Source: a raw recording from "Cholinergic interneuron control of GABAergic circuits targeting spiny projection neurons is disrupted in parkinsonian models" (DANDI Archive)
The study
The authors examine how striatal cholinergic interneurons, which release acetylcholine, act through GABAergic interneurons on spiny projection neurons, comparing healthy mice with mouse models of Parkinson's disease.

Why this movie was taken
It is one of many repeated trials collected to measure electrically evoked acetylcholine release in control and Parkinson's-model mice; it was not chosen for what it shows. This is a control male C57BL/6 mouse (mouse 1, slice 3, field 2, trial 1): striatum in a live 280 µm sagittal slice, two-photon imaging at 920 nm. GRAB-ACh3.0 is a membrane sensor that brightens when it binds extracellular acetylcholine. Left: fluorescence, fixed contrast. Right: dF/F against the 3 s before the pulse, from -20% (black) to +150% (white). One electrical pulse is logged at 4.95 s, from a bipolar electrode outside the field. The 240 frames run from 0 to 12.28 s, about 51 ms apart. The disc is 50 µm across; black corners and central dot are unscanned. Frames are smoothed over 3 frames and in space, so fast or fine changes are blurred; flicker is photon noise. Motion and bleaching were not corrected. Orientation may be rotated or mirrored. Any drug condition for this trial is not stated in the caption.

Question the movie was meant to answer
Does extracellular acetylcholine signal change around a single electrical pulse in control striatum and, if so, when, where and for how long?

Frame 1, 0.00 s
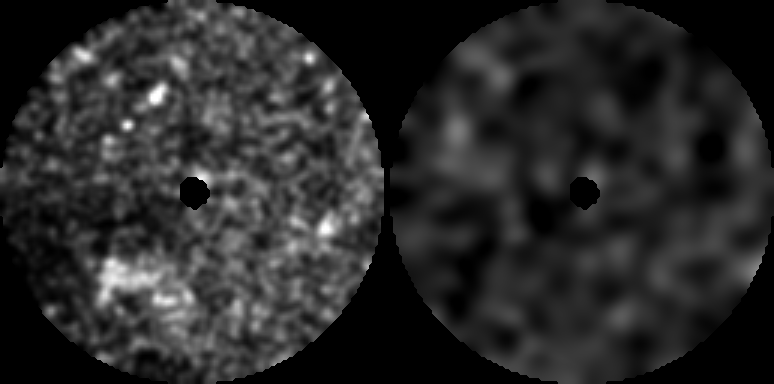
The striatal tissue is at rest, about five seconds before the pulse, and any acetylcholine present comes from spontaneous activity. In striatum generally, cholinergic interneurons are only a percent or two of the neurons, yet their axons branch so densely that a 50 µm field probably contains many release sites and may hold no cholinergic cell body. Many of these cells fire on their own in slices. Acetylcholinesterase quickly destroys what they release, so the extracellular level reflects a balance between release and breakdown. The transmitter acts on muscarinic receptors and on nicotinic receptors, including those on GABAergic interneurons that inhibit spiny projection neurons.

GRAB-ACh3.0, built on a muscarinic receptor scaffold, reports acetylcholine reaching the membranes that carry it. Its fine-grained signal fits densely packed neurites, while the brighter patch and puncta probably mark membrane-rich or strongly expressing structures, or autofluorescence, rather than release sites. Dimmer areas may be unlabelled somata or fibre bundles. Relative to the later pre-pulse baseline, dF/F stays mostly near zero, with weak scattered blotches that photon noise could explain, so no organised release is evident. The pulse will test whether axons excited together, directly or through other inputs, can outpace acetylcholinesterase.

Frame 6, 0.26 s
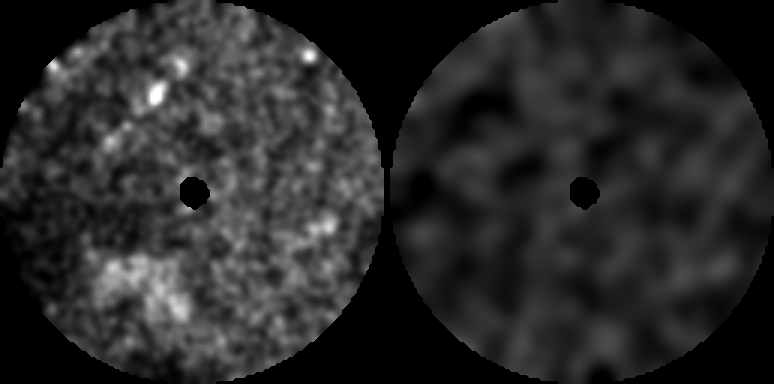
Acetylcholine stays at its resting level over this quarter second, with spontaneous release and acetylcholinesterase still roughly in balance. The weak dF/F blotches fade or reappear elsewhere within about 0.1 s, without growing or spreading across the tissue. In other work, GRAB-ACh3.0 takes several hundred milliseconds or more to dim after acetylcholine leaves, so patches this brief fit photon noise better than local release. Small or very local release events could still be hidden in that noise, and a steady tone would already be included in the baseline.

The brighter patch and puncta hold their places, which supports reading them as structures rather than release events. Several puncta lie in a line with fainter signal between them, so they probably belong to one sensor-bearing process, either a beaded axon or a dendrite passing in and out of the focal plane. Their brightness does not identify the cell as cholinergic, because the sensor marks membranes that detect acetylcholine, not those that release it.

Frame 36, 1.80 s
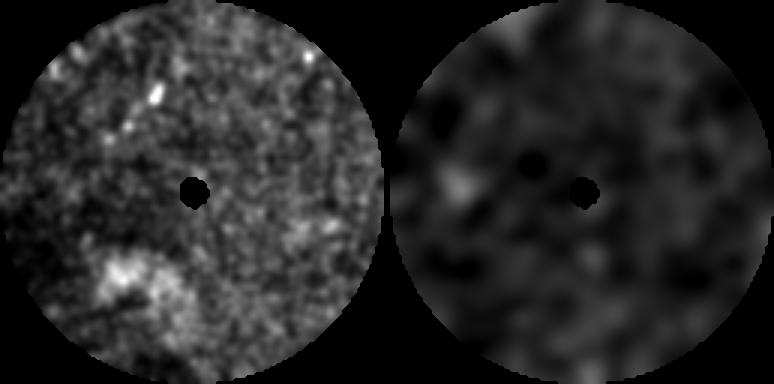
Acetylcholine stays near its resting level for another 1.5 s, with no rise shared across the tissue. In slices, cholinergic interneurons commonly fire a few spikes per second, so axons crossing this field may well have released transmitter during this time. If they did, the release was probably too small, local or poorly synchronised to stand out, or acetylcholinesterase kept it at a steady tone that dF/F cannot show.

The strongest candidate for local release is a small dF/F spot at 1.80 s in the dim tissue on the side nearer the large patch. It is absent at 1.54 s, and sparse sensor signal there makes photon noise look larger as a fraction of baseline. A real release event should fade over several hundred milliseconds, so the spot needs to persist before it counts. The beaded process and patch stay in place, so the tissue has not noticeably drifted.

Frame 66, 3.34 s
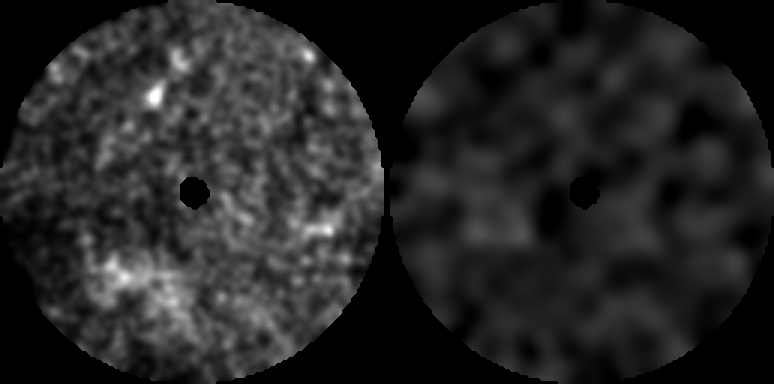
Acetylcholine remains near its resting level, with release and breakdown showing no lasting imbalance in this field. The candidate release spot from 1.80 s is gone by 2.06 s. GRAB-ACh3.0 that had bound a real puff of transmitter would probably still be partly bright a quarter second later, so photon noise is the better explanation. Weak dF/F patches appear in the same sparsely labelled tissue at 2.06, 2.83 and 3.34 s, but they shift position and none persists or spreads.

Most of this interval lies inside the 3 s used as the baseline, so its average dF/F is near zero by construction. Constant acetylcholine tone would therefore be invisible, but a strong, coordinated burst of cholinergic firing should still stand out, and none does. The brightest bead of the process stays put while its fainter neighbours and the large patch vary in clarity, probably from noise or a slight focus shift rather than transmitter binding.

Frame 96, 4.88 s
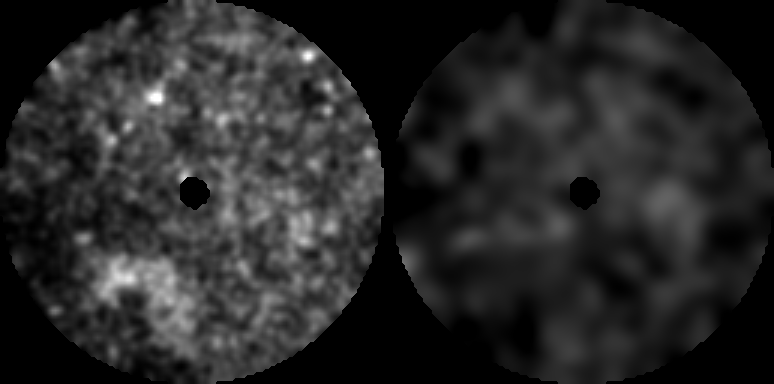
Acetylcholine holds at its resting level until about 4.83 s, then the sensor signal is higher across much of the field at 4.88 s, most clearly around the centre and beside it, on the side away from the large patch. Averaged over the field, this one step is about 7% of baseline, against usual frame-to-frame changes of about 1% and none above 3% earlier, so it is too large for ordinary flicker even though no single spot stands out. Because each image blends three frames, this one may include the first milliseconds after the 4.95 s pulse, so it cannot be called release before stimulation. It should grow in the next frames if axons fired together are releasing transmitter faster than acetylcholinesterase removes it.

Just before the step the whole field sits 2 to 3% below baseline. The signal has dimmed slowly since the start, which fits bleaching better than falling acetylcholine tone, because the same slow dimming occurs before the pulse in other control trials. The beads beside the brightest one reappear in the same line, supporting a single process. The large patch keeps its arched shape around a darker area, perhaps membrane bordering an unlabelled soma, and the tissue has not noticeably drifted.

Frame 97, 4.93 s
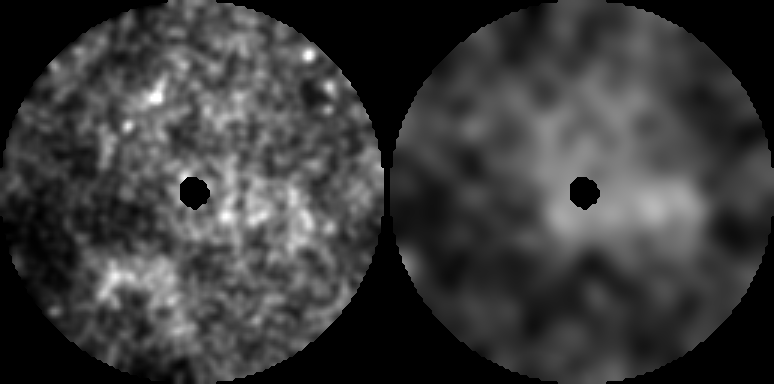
Acetylcholine now begins to climb above its resting balance, because the pulse has probably fired many cholinergic axons together and their release outpaces acetylcholinesterase. GRAB-ACh3.0 brightens within one frame over a continuous region tens of micrometres wide around the centre, raising the field average by about a quarter. This is broader and stronger than any earlier blotch, and strongest in the neuropil beside the centre, where the lift at 4.88 s was clearest. That growth supports the lift as the blended leading edge of the response, not release before stimulation.

Release from many sites, merging by diffusion, could produce such a broad rise, but no single site is resolved. The centre has gained about 60% and the rim only about 13%, yet other strongly responding control trials also brighten at the centre first. The lead therefore most likely comes from the scan reaching the centre later in each sweep, not from acetylcholine spreading outward or from fewer active axons at the rim. The large patch scarcely changes, so its brightness does not mark a release hotspot.

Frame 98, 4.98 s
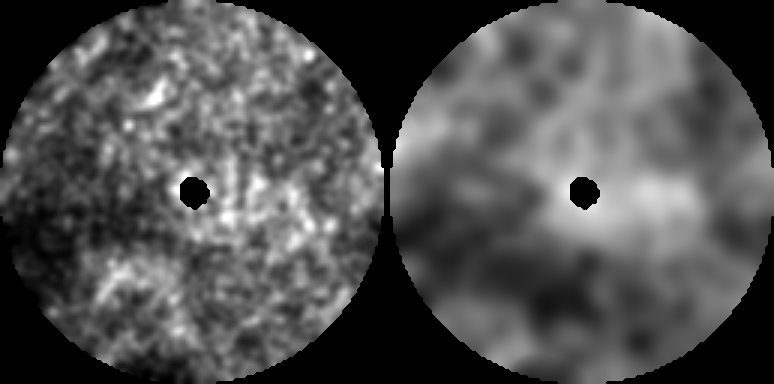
Acetylcholine keeps building up, with release after the pulse still outpacing acetylcholinesterase across most of the field. GRAB-ACh3.0 doubles its rise, to about 50% above baseline on average. It brightens further around the centre and in the neuropil beside it that led at 4.93 s, and much of the rim has now joined, most strongly along the edge beyond the dim tissue. This probably reflects many axons releasing almost together. Sensor binding also takes time, and the three-frame blend stretches the onset, so the climb need not mean that release itself is continuing.

The rim's gain suggests that its weakness at 4.93 s was mainly timing and gives no evidence of a travelling wave. The response remains uneven: the large patch itself gains only about 9% and the sparsely labelled tissue next to it little more, while the neuropil between the patch and the centre gains about 60% and the rim beyond the patch about 55%. Because dF/F already corrects for baseline brightness, fewer sensors alone would not explain a bright patch that barely responds. Its light probably comes largely from autofluorescence or from sensor that extracellular acetylcholine cannot reach, though a local lack of transmitter is not excluded. The small dark gaps change shape between frames, so they cannot yet be assigned to cell bodies.

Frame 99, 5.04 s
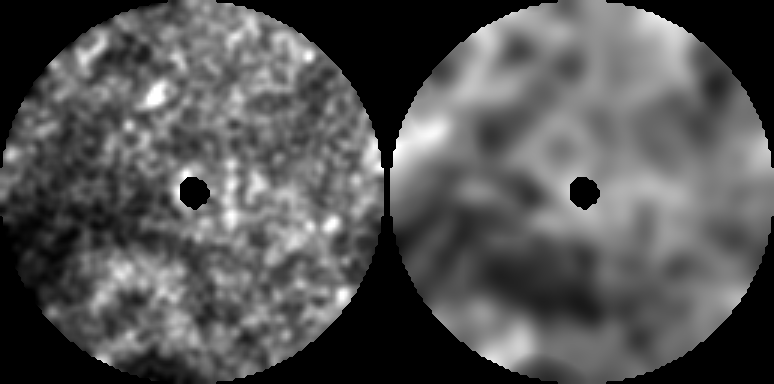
Acetylcholine's steep rise is levelling off about 0.1 s after the pulse, so new release probably no longer outpaces acetylcholinesterase. GRAB-ACh3.0 averages about 56% above baseline, with no further broad jump. The neuropil around and beside the centre dims while most of the rim brightens, most strongly at the edge beyond the dim tissue and beyond the large patch. The same opposite change occurs in other strongly responding control trials, as expected if each sweep reaches the centre later than the rim. The centre has therefore probably begun to decline, and the rim's gain does not show acetylcholine moving outward.

The large patch rises by only about 12% while neuropil on both sides of it, toward the centre and toward the rim, rises by 55% or more. The weak zone is thus the patch and some of the dim tissue beside it, which favours unresponsive fluorescence there over a wide gap in cholinergic axons. Two small gaps opposite the patch keep their places and could be unresponsive structures, but neighbouring frames share blended data, so they need to persist longer.

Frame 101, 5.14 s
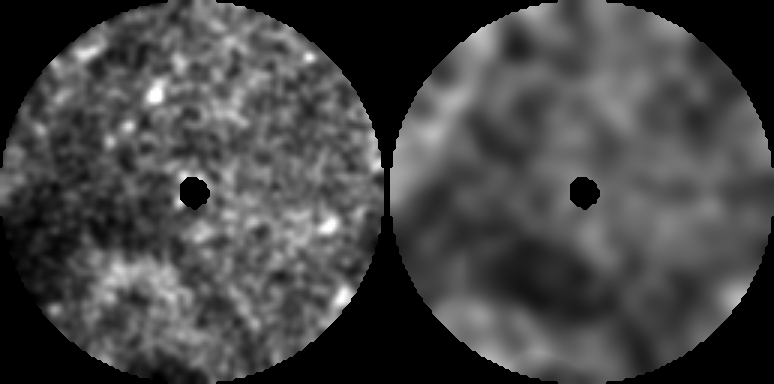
Acetylcholine has passed its peak, and clearance by acetylcholinesterase and diffusion now probably outpaces release. GRAB-ACh3.0 dims in two successive steps across the centre, the neuropil beside it and most of the rim, from an average of about 56% to 38% above baseline at 5.14 s. This shared fall confirms that the dimming around the centre at 5.04 s was the start of decline. About 0.2 s after the pulse it is fast for a sensor whose off time in slices has been reported as 0.9 to 3.7 s [PMC9363114], but other control trials fall equally fast and the tissue shows no shift, so focus change is not needed to explain it. Because the sensor lags, free acetylcholine has probably fallen further than the signal.

The edge beyond the dim tissue dims too but remains among the strongest responders, while the large patch is only about 5% above baseline. The patch was already weak at 4.98 s, in a blend sharing no raw frames with this one, so the difference is probably real. The small ring-like gap near the centre dissolves, so it was probably noise rather than a cell body.

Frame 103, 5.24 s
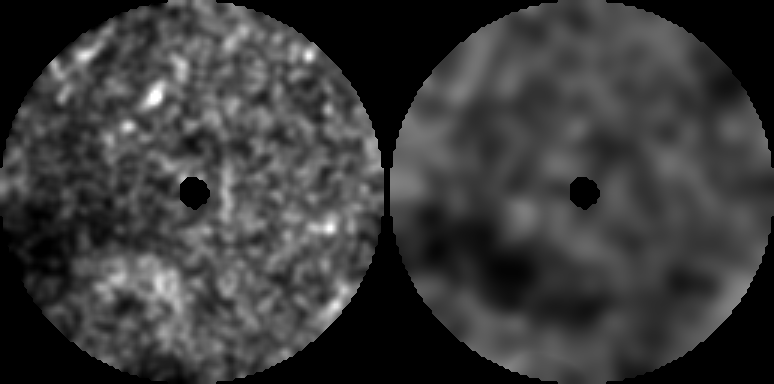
Acetylcholine keeps being cleared about 0.3 s after the pulse, with acetylcholinesterase and diffusion still outpacing any release. GRAB-ACh3.0 dims across nearly the whole field at 5.19 and again at 5.24 s, to rather less than half its peak, yet most tissue remains above baseline. The edge beyond the dim tissue loses much of its excess but is still the strongest broad region, so the response becomes more even as it shrinks. A shared decline fits breakdown throughout the neuropil better than acetylcholine moving from one place to another.

The large patch and part of the dim tissue beside it now form a band at or slightly below baseline, while the neuropil between the patch and the centre is still about 30% above. Cholinergic interneurons can pause after synchronous activation, which could lower tone, but a dip confined to unresponsive or sparsely labelled tissue is more likely noise or the return of a weak signal to baseline. The small brighter spot bordering this band stands out mainly because its surroundings fade, so it is not evidence of renewed release.

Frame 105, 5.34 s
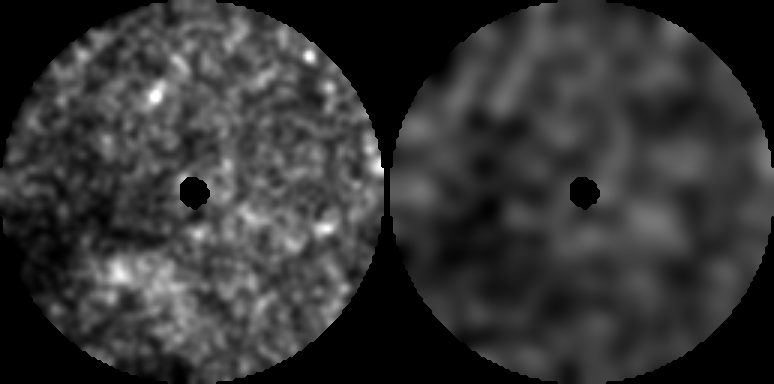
Acetylcholine is still falling back toward rest about 0.4 s after the pulse, but GRAB-ACh3.0 now dims in smaller steps, leaving much of the neuropil weakly above baseline, about 18% on average or a third of the peak. That slower tail probably reflects sensor unbinding as well as residual transmitter, so it need not mean that release continues. In other striatal work, nicotinic receptors on GABAergic interneurons drive disynaptic inhibition of spiny projection neurons within 400 ms [PMC9142149], so any such inhibition probably began before this part of the tail.

The large patch returns to about baseline, and the remaining below-baseline spots lie in the dim tissue beside it, where they shift between frames. This weakens a cholinergic pause as their cause and favours noise where little light is collected; the neuropil between the patch and the centre is still more than 20% above baseline. The small spot bordering the dip fades, supporting the view that it was not renewed release. A modest brightening beside the centre, on the side away from the dim tissue, is still within flicker and needs to persist.

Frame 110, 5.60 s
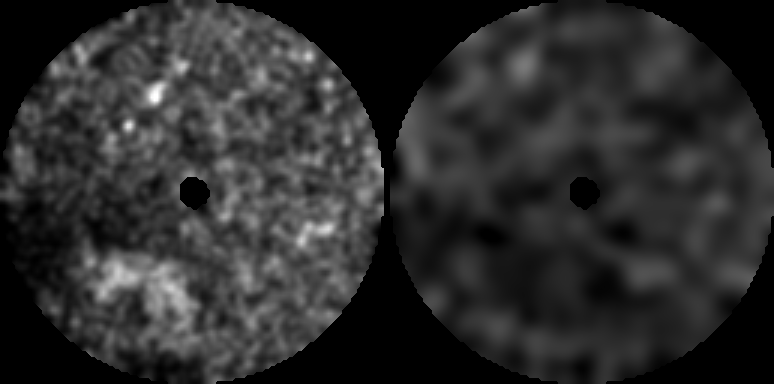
Acetylcholine is approaching its resting level about 0.65 s after the pulse, so acetylcholinesterase and diffusion have removed most of what the axons released and nothing sustained replaces it. GRAB-ACh3.0 dims gradually to about a fifth of its peak rise, leaving a weak excess mainly in the neuropil on the beaded process's side of the centre. The sensor still lags, so free acetylcholine probably returned sooner. In other striatal work, released acetylcholine also activates M2/M4 autoreceptors on cholinergic terminals, which could help keep the event brief, though this movie cannot test that.

The brightening beside the centre at 5.34 s lasts one more frame, then fades, which argues against renewed release. Parts of the tissue between the centre and the patch, and beside the patch, settle at or slightly below baseline. A pause in cholinergic firing could lower tone there, but the dips are small and their darkest spots shift from frame to frame, so noise remains likelier.

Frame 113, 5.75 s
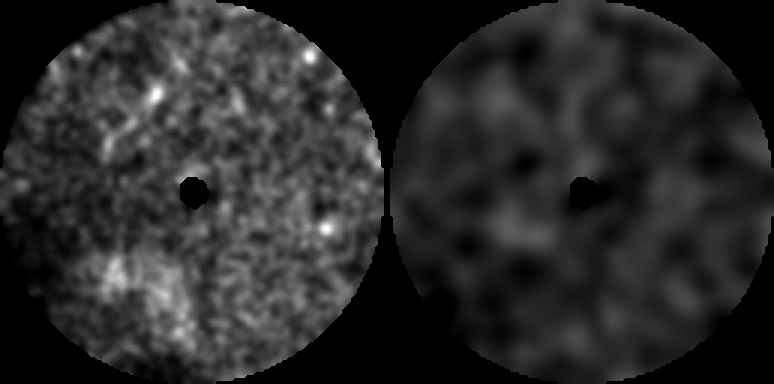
Acetylcholine is close to its resting level about 0.8 s after the pulse, so release and acetylcholinesterase are probably nearing balance again. The weak GRAB-ACh3.0 excess on the beaded process's side of the centre breaks into shifting patches: its strongest spot at 5.60 s gives way to near- or below-baseline signal by 5.75 s. The field average is still about 5% above baseline, roughly an eighth of the peak once slow bleaching is allowed for, so a small tail of bound sensor probably remains. No second rise shared across the field appears.

The neuropil between the centre and the large patch, which had faded nearly to baseline at 5.60 s, brightens again to about 30% by 5.75 s. This is confined to an area a few micrometres wide and may be noise, residual signal or a small late release, so it needs to persist. The beaded process now shows as a nearly continuous strand from its brightest bead toward the dim tissue, strengthening the single-neurite reading. Two puncta on the opposite side sharpen without a clear matching dF/F rise, so they are not evidence of release.

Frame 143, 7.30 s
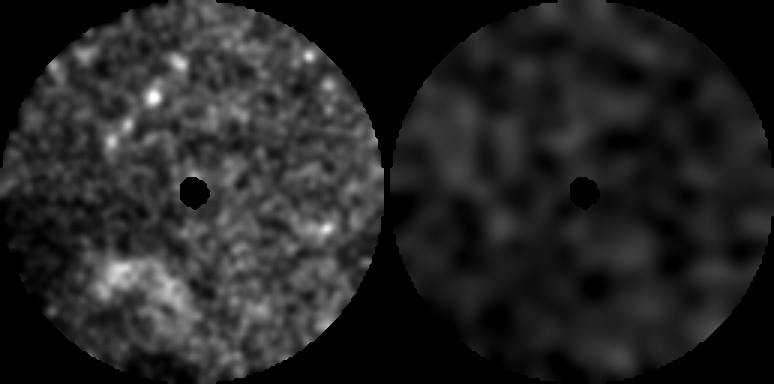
Acetylcholine returns to its resting level across the field and stays there until 2.35 s after the pulse, so release and acetylcholinesterase are probably balanced again. GRAB-ACh3.0 loses the last faint, widespread excess seen at 5.75 s, which suggests that a small tail of sensor unbinding was still present then. The spot between the centre and the large patch stays about 30 to 40% above baseline at nearly the same place until 6.06 s, about 0.4 s in all, then drops to baseline by about 6.1 s. It is the longest-lived local excess outside the main response and too long for frame blending alone. A small, late or spontaneous release is possible, but it lies in dim tissue, occurs once, ends abruptly for this sensor and only slightly exceeds the strongest chance excesses in other control trials, so it stays unproven.

No shared dip or second rise follows, so neither a strong pause nor synchronous rebound firing is evident, though changes in a few axons could be hidden in flicker. A dark area beside the centre at 7.04 s vanishes by 7.30 s, favouring noise. The beaded process's fainter beads disappear and return in the same line, consistent with slight focus changes or noise around a stable neurite.

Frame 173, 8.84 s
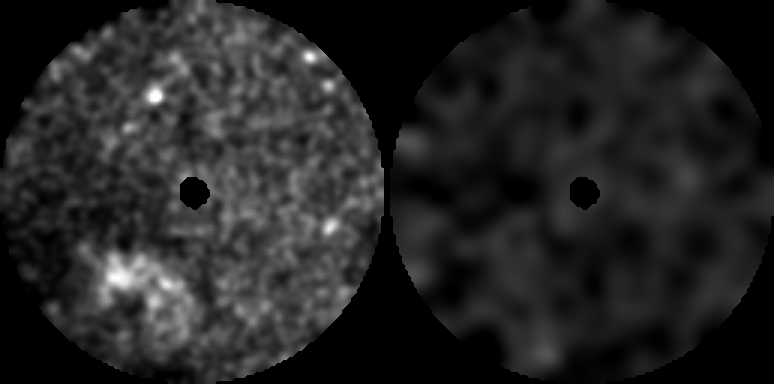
Acetylcholine stays at its resting level from about 2.35 to 3.9 s after the pulse, so the single pulse leaves no lasting, field-wide imbalance between release and acetylcholinesterase. GRAB-ACh3.0 shows no abrupt shared rise or fall. A dark arc between the beaded process and the centre at 7.55 s is gone by 7.81 s, and small bright spots near the process at 7.81 s and between the patch and the centre at 8.32 s do not persist. Each is more likely noise than a pause or puff of release, because a real puff should fade more gradually on this sensor.

Cholinergic interneurons may have resumed their usual firing, but unsynchronised spikes would probably merge into a tone the baseline hides. The field now averages 1 to 2% below baseline. This continues the slow dimming seen before the pulse, which also occurs in other control trials and includes the unresponsive patch, so it is probably bleaching rather than reduced tone. It is far too slow to explain the decline after the response. The brightest bead and the patch's arch keep their places, so the tissue remains stable.

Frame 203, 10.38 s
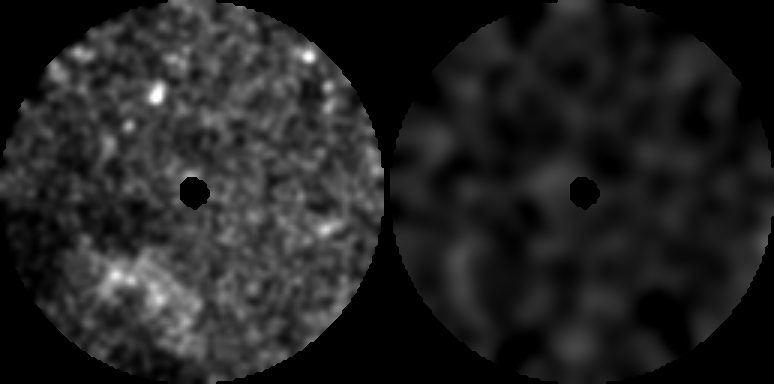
Acetylcholine stays at its resting level from about 3.9 to 5.4 s after the pulse, with release and acetylcholinesterase still probably in balance and no delayed second wave of release. GRAB-ACh3.0 shows no shared rise. The largest local change is a below-baseline area between the centre and the beaded process at 9.87 s, largely gone by 10.12 s. A pause in cholinergic firing should lower tone over a wider area, so this is more likely noise or a focus change. Curved dF/F streaks at the same moment, while the brightest bead dims and stretches, suggest slight tissue movement during the scan rather than release along fibres.

The process's beads fade and return along the same line, and the patch keeps its general arch with less distinct lobes, so the same structures remain in view. The steady rest strengthens the reading of one brief, pulse-linked event, although small or unsynchronised release could still be hidden.

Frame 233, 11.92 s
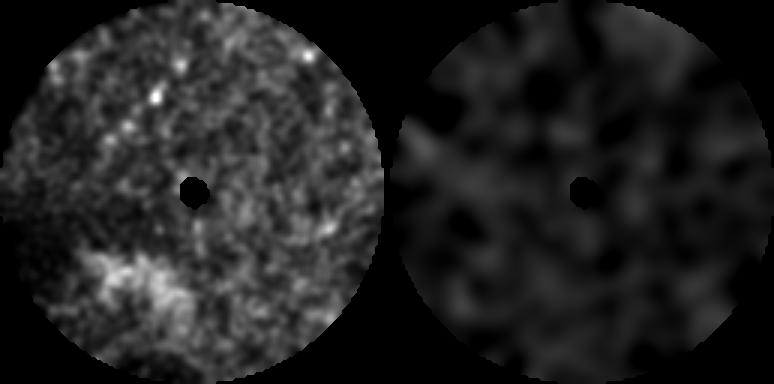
Acetylcholine stays at its resting level from about 5.4 to 7 s after the pulse, so release and acetylcholinesterase are probably still balanced. GRAB-ACh3.0 shows no shared rise or fall. A faint excess between the centre and the patch at 11.15 s is gone by 11.41 s, when a below-baseline band crosses from the rim toward the centre, and that band is gone by 11.66 s. Such brief, unrelated changes fit noise or slight movement better than a puff or pause.

The brightest bead now has fainter beads on both sides along one line, consistent with a neurite continuing past it.

Over this trial, the field has shown one brief acetylcholine event, broad but uneven, peaking within about 0.1 s of the pulse and nearly over by 0.65 to 0.8 s. That fits synchronous axonal release followed by rapid clearance, though whether the pulse drove cholinergic axons directly or through other inputs cannot be told here.

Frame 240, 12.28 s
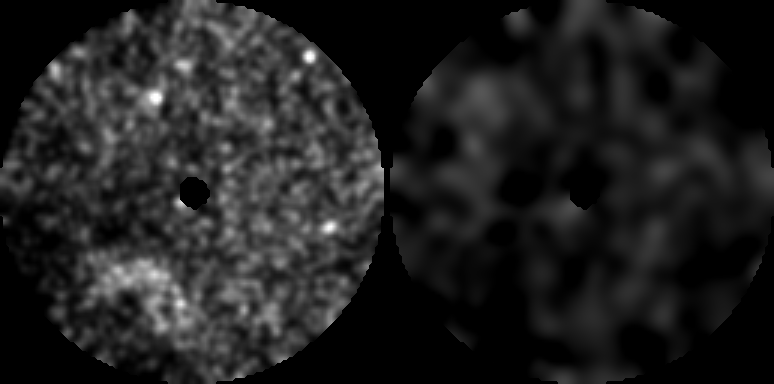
Acetylcholine stays at its resting level to the end of the trial, about 7.3 s after the pulse, so release and acetylcholinesterase still appear balanced. GRAB-ACh3.0 shows no shared rise or fall. A weak excess between the beaded process and the nearby rim appears at 12.23 s and widens slightly at 12.28 s. Those two images share blended data, and the last one is grainier, probably because fewer frames were available to average, so noise is likelier than a spontaneous puff. The recording ends before persistence could decide.

The process's fainter beads nearly vanish by 12.28 s while its brightest bead stays. The patch's arch again borders a darker area, consistent with labelled membrane beside an unlabelled soma, though this remains a guess.

The single brief event after the pulse therefore remains the only clear field-wide acetylcholine change. Because this is one trial, its reliability and pharmacology remain untested here.

